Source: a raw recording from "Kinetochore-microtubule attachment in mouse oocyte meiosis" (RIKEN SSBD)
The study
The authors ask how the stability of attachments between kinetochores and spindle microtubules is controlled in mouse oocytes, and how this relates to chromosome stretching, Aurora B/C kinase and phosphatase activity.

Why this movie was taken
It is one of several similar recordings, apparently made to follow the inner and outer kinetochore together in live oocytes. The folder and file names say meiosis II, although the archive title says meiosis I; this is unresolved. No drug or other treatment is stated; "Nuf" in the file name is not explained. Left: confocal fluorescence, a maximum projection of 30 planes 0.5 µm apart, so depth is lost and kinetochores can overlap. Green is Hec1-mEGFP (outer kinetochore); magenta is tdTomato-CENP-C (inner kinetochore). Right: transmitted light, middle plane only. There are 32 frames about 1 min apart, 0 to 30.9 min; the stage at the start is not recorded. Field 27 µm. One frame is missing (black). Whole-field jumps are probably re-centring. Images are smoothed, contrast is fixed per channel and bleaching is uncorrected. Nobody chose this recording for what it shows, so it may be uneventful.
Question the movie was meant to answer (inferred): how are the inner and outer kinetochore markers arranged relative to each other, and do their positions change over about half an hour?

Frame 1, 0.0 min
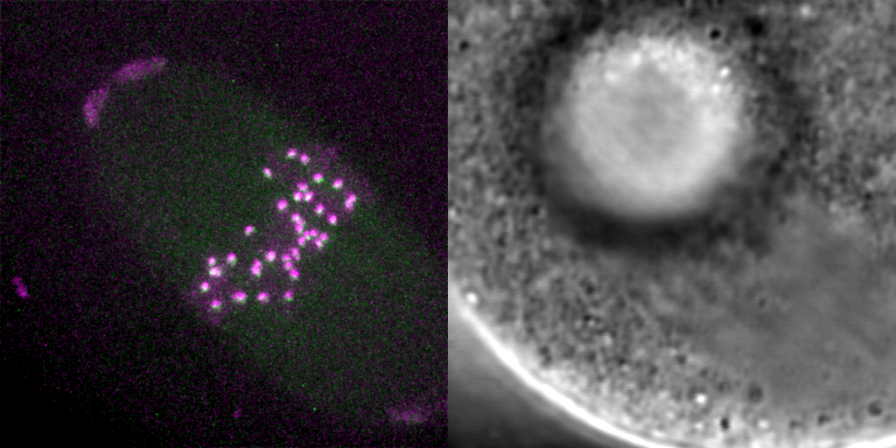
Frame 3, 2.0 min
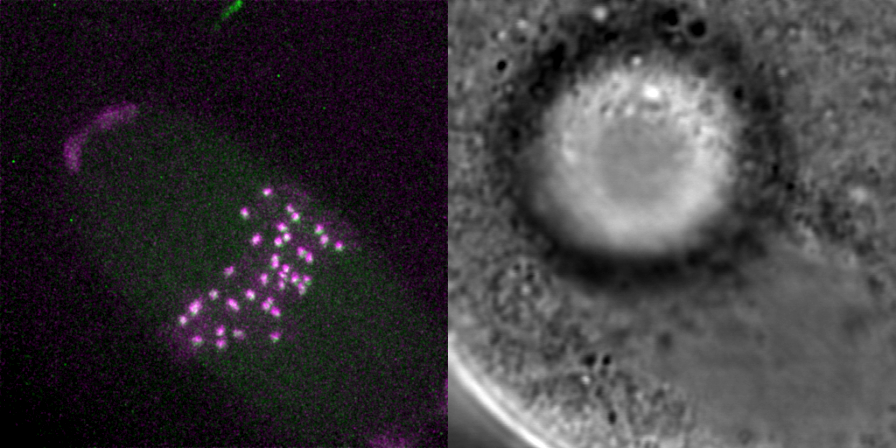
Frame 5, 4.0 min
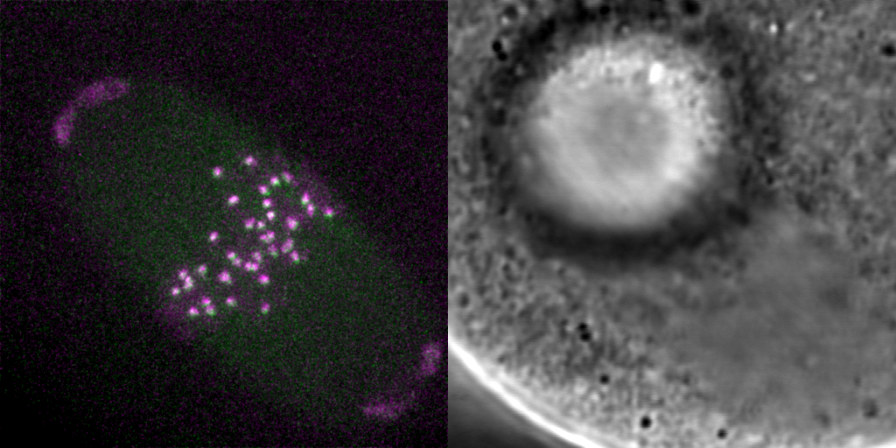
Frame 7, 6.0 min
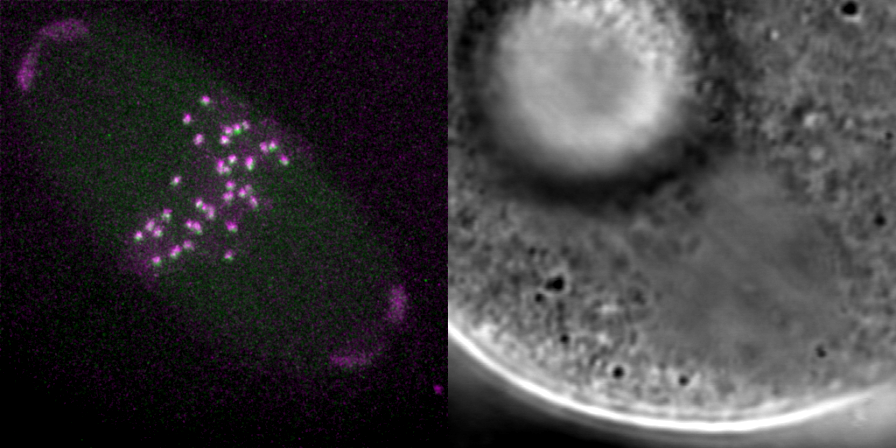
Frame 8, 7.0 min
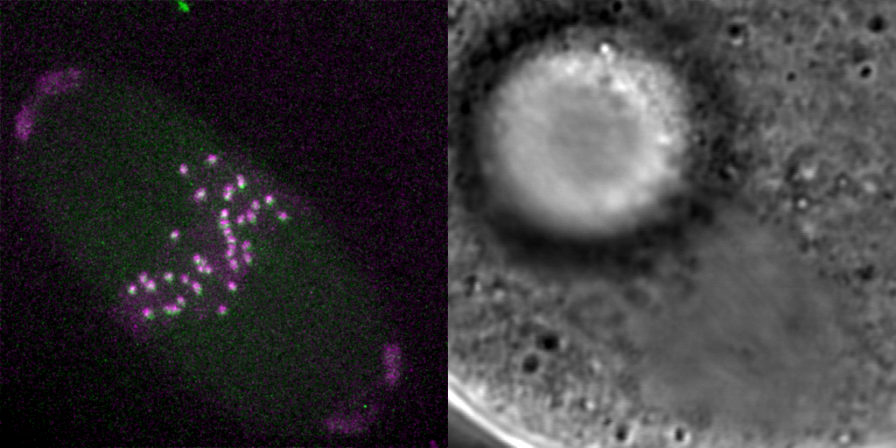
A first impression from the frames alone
The inner-kinetochore channel marks the spindle poles as broad arcs or paired patches. Seen: tdTomato-channel material caps both poles from the first frame, as a curved arc at the droplet-side pole and often as two patches about 4 µm apart at the other. It has no Hec1 counterpart and lasts for 30 min. Established: CENP-C is a centromere protein, and acentriolar poles in mouse oocytes are built from MTOCs. Inference: tagged CENP-C may bind an MTOC component, excess protein may collect there, or it may be autofluorescence or tdTomato-driven aggregation. None of these is explained by the background. An arc or split patch fits an MTOC ring seen from the side.

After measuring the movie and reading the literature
Tagged kinetochore protein caps egg spindle poles
In 4 of 4 mouse-egg recordings examined from the folder labelled meiosis II, an introduced fluorescent protein that normally sits on chromosomes also forms a cap at the ends of the spindle, with a much fainter signal from a second such protein in the same place; why it collects there was not tested.

What was not tested comes first: no movie here has a pole marker, tdTomato alone or an uninjected oocyte, so the identity of the caps and their cause are inferred.

CENP-C normally sits at centromeres. In 4 of 4 oocytes from the folder labelled meiosis II, tdTomato-CENP-C also caps the spindle ends. In the main movie it forms an arc at one pole and two patches 4.2 um apart at the other. The better-placed patch stays 12.96 +/- 0.14 um from the chromosome plate in 26 measured frames while the field jumps. One tilted pole in L6 looks hollow, which suits a ring, but that is one pole of one oocyte. The one usable meiosis I movie shows only faint late patches.

The reader's 'no Hec1 counterpart' is wrong. Hec1-mEGFP is weakly raised at the caps: green exceeds the neighbouring spindle interior in 90 of 96 patch measurements from four oocytes, while the control step goes the other way. Some of this green may be tdTomato bleed-through. In the tracked patch red fell from 53.5 to 43.3 with green steady, and L6 and L25 agree, but the broad mask in the main movie shows green falling too, and L7 red did not fall. Green spilling into red is ruled out as the main source by the lower green/red ratio at poles than at kinetochores.

Could processing make this? Maximum projection loses depth, so a cap could lie above or below the pole in a single view, and ring, shell and arc are not separable. It is unlikely to create caps at opposite ends of four differently placed spindles. Projection should favour the thick spindle interior, against a green excess at its tip (inference). Smoothing blurs and gamma rescales each channel; neither moves signal between channels. Excerpting and missing frames do not matter to a feature present throughout.

The best explanation, at about 55%, is surplus introduced fusion protein on acentriolar pole material. It also coats chromosome arms. Against this, L22 has very strong arm signal but only faint pole patches. tdTomato stickiness is the main rival.

The source paper could not be opened; its record does not mention the caps. The nearest paper opened describes a disputed report of MIS12, a direct CENP-C partner, at mouse oocyte poles; CENP-V-GFP shows arms plus poles. What remains new is these two tags at MII poles; my search covered only titles and abstracts. A physiological pole pool is possible but unlikely.

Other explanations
1. tdTomato itself, or its aggregation, sticks to poles (about 20%). For: no tdTomato-alone control. Against: a different fusion shows weak signal at the same place in four of four MII movies, but part of that green could be bleed-through.

2. Physiological pole pool of CENP-C (about 12%). For: its partner MIS12 was reported at mouse oocyte poles. Against: a later study did not reproduce that, and arm coating shows the tagged protein is not a faithful marker. Not tested.

3. Autofluorescence of pole material (about 8%). For: signal in both channels; no unlabelled control. Against: in the tracked patch red fades and green holds, as at kinetochores. But fractional red loss at poles and kinetochores, first to last third, does not match closely: main 39% and 29%, L25 30% and 23%, L6 26% and 35%, L7 none and 27% (computed), so bleaching does not identify the fluorophore.

4. Bleed-through. mEGFP into red is excluded as the main source: in each movie green/red is lower at poles (0.06-0.42) than at kinetochores (0.16-1.01). tdTomato into green is not excluded as a contributor: against it, red fell 19% with green unchanged in the tracked patch, L6 green stayed 5.5 while red fell 17.7 to 13.1, and L25 green was 1.5 to 1.7 while red fell 24.4 to 17.1; for it, the main-movie broad mask (2.7 to 1.9).

5. Misaligned chromosomes. Excluded for the caps: they lack bright foci. One L7 patch does have a focus and moves to the plate, so it is a chromosome.

6. Projection or processing: a fixed pattern is excluded because the cap moves with the spindle; see full report.

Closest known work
Nearest opened: PMC13336412 (opened). It says Bai et al. 2020 (dev185322; not opened) reported MIS12 at spindle poles rather than kinetochores in mouse oocytes; its own antibody staining showed neither location and it places MIS12-MYC at kinetochores. It also cites direct binding of CENP-C to the MIS12 complex. Same: kinetochore protein at mouse oocyte poles. Differs: MIS12, disputed. Left as new: tagged CENP-C, with weaker tagged Hec1, as caps at living MII poles, in 4 of 4 oocytes, mechanism unknown.
PMC8586017 (opened passages): CENP-V-GFP RNA covers chromosomes, marks MTOCs and is enriched at MI and MII poles. Same pattern; CENP-V is a different, microtubule-binding protein.
PMC3659288 (opened passages): Hec1 forms kinetochore foci through M phase in mouse oocytes; cites a Hec1-Hice1 role at centrosomes. Passages read do not describe pole caps.
PMC7253481 (opened passages): same group, injected tdTomato-CENP-C; no pole signal reported in passages read.
PMC12214816 (opened passages) and PMC7868151 (opened passages): nothing on CENP-C at poles in passages read.
PMC4501430 (abstract only): MTOCs merge into two poles.

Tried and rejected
The first automatic comparison used an all-round surround that mixed spindle interior with outside, so part of its green excess was the spindle edge; replaced by an axis profile and shape-matched shifted controls, which gave smaller green excesses. L10 was rejected as an unlabelled control: no kinetochores, no demonstrable pole in view, contrast stretched to noise. Absolute comparisons between movies were rejected because contrast is set per movie; bright green needles dominate L25. An MI-to-MII change cannot be measured: L22 has 1.5 um steps and different contrast. The bright L7 patch was rejected as pole material. Bleaching was tried as a fluorophore test and is only suggestive.

